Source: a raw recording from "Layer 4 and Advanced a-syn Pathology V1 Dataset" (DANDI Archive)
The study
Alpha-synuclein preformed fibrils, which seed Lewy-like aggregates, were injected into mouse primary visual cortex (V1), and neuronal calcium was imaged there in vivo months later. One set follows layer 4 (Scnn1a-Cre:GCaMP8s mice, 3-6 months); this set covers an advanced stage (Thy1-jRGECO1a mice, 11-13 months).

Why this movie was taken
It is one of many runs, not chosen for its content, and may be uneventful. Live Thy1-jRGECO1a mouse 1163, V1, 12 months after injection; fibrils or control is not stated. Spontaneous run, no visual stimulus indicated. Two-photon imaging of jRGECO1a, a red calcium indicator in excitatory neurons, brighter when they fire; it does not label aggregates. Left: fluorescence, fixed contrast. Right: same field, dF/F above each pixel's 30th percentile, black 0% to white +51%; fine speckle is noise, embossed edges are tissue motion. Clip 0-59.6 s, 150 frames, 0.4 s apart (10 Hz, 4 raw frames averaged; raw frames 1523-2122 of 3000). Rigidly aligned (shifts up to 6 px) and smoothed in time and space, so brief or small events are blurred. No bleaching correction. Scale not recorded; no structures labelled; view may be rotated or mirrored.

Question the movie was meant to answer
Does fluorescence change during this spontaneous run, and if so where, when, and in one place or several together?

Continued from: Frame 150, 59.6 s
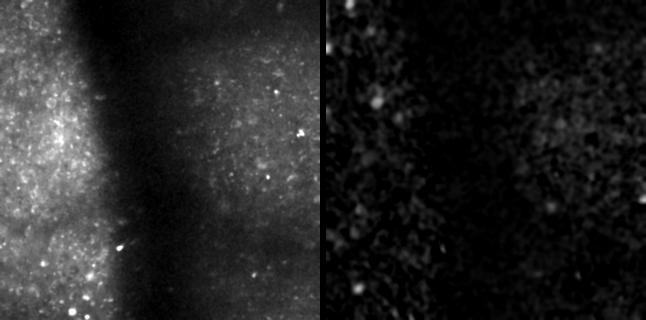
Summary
Excitatory neurons in this V1 patch share synaptic input, so jRGECO1a can rise together in their dendrites and axons while individual somata fire on their own schedules. Through the clip, near-silence alternated with brief neuropil bouts. After weak lifts near 1.6, 5 and 8 s, the clearest bout spread across both sides of the dark band, probably a vessel, at 11.2-11.6 s, reaching about 19% on the brighter side and 14% on the dimmer. The brighter neuropil had largely cleared by 12.4 s, but several probable somata stayed bright for 1-3 s. The indicator halves in about 110-180 ms in Thy1-jRGECO1a mice (PMC6181368), so continued spiking is likelier than slow clearance. Further bouts, mostly 5-10%, came near 13.6, 16, 20, 24-26, 28, 32, 35-36, 38, 41, 43-44, 47, 51-52.8, 54, 56.4 and 58.8 s, some weak enough that axial motion could contribute.

Few cells were active at once, sometimes in quiet neuropil, as at 27-28, 41.6 and 57.2 s. Brain movement mixed with the signal, especially at 11-14, 25-26, 41, 42-45 and 52-54 s. The clip ended much as it began, with no clear lasting change in activity.

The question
Partly answered. Fluorescence does change, both in several places together and at single sites. The 11.2-12.4 s sequence shows this best: neuropil rises on both sides of the band, then collapses while rings persist and the tissue is still displaced. Rings at 28.4 and 33-36 s are probably one soma firing repeatedly, and those near 12, 45 and 57 s another. At 41.6 s, compact sites stand out against near-silent neuropil.

Timing and place are clear for these strong events, but not for weak diffuse lifts or changes during movement, when pits flank static bright spots. In a steadier recording from another mouse, shared lifts of several percent occur with shifts of 0.3 pixel or less, so such lifts need not be movement. Changing blood volume can also alter two-photon signal by about 1% on average without any activity (PMC12119086). Spikes are not resolved, behaviour is not recorded here, and treatment is unknown, so nothing can be attributed to synuclein pathology.

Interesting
1. Some cells are active together repeatedly. The ring near the bright bodies, a cell at the field's edge and a soma-sized site across the band brighten together near 12, 45 and 57 s (pairwise correlations 0.60-0.74, above every time-shifted comparison). A separate pair far from the bright bodies fires together near 28, 35 and 40 s, when the first group is quiet. Small co-active groups may therefore dominate activity. Confidence is moderate, since there are only a few episodes and the sites were chosen for being bright. Tracking somata across all 3000 frames and testing against shuffled data would help. Greater synchrony and spontaneous activity were reported in somatosensory cortex after striatal fibril injection (PMC8643497), so comparing groups with known controls would be worthwhile.

2. The band's edge brightens in lulls (37.6-40, 48.8-49.6, 55.6 s) and darkens around movement. At the strongest movements it darkens on one margin while the opposite margin brightens, and it shifts up to about 3 pixels while tissue beside it moves half a pixel or less. A shifting vessel shadow, as the brain tilts or moves in depth, fits better than a change in vessel diameter. I am confident of the pattern and moderately confident of this cause. A plasma dye, depth stacks and pupil and locomotion recording could settle it.

3. Several intensely bright bodies stay bright with little dF/F. They may be lysosomal indicator, known in Thy1-jRGECO1a lines (PMC6181368), or lipofuscin, or unhealthy, overloaded cells. Confidence is low. Spectral imaging and matched histology for LAMP1, NeuN and phosphorylated synuclein would test this.

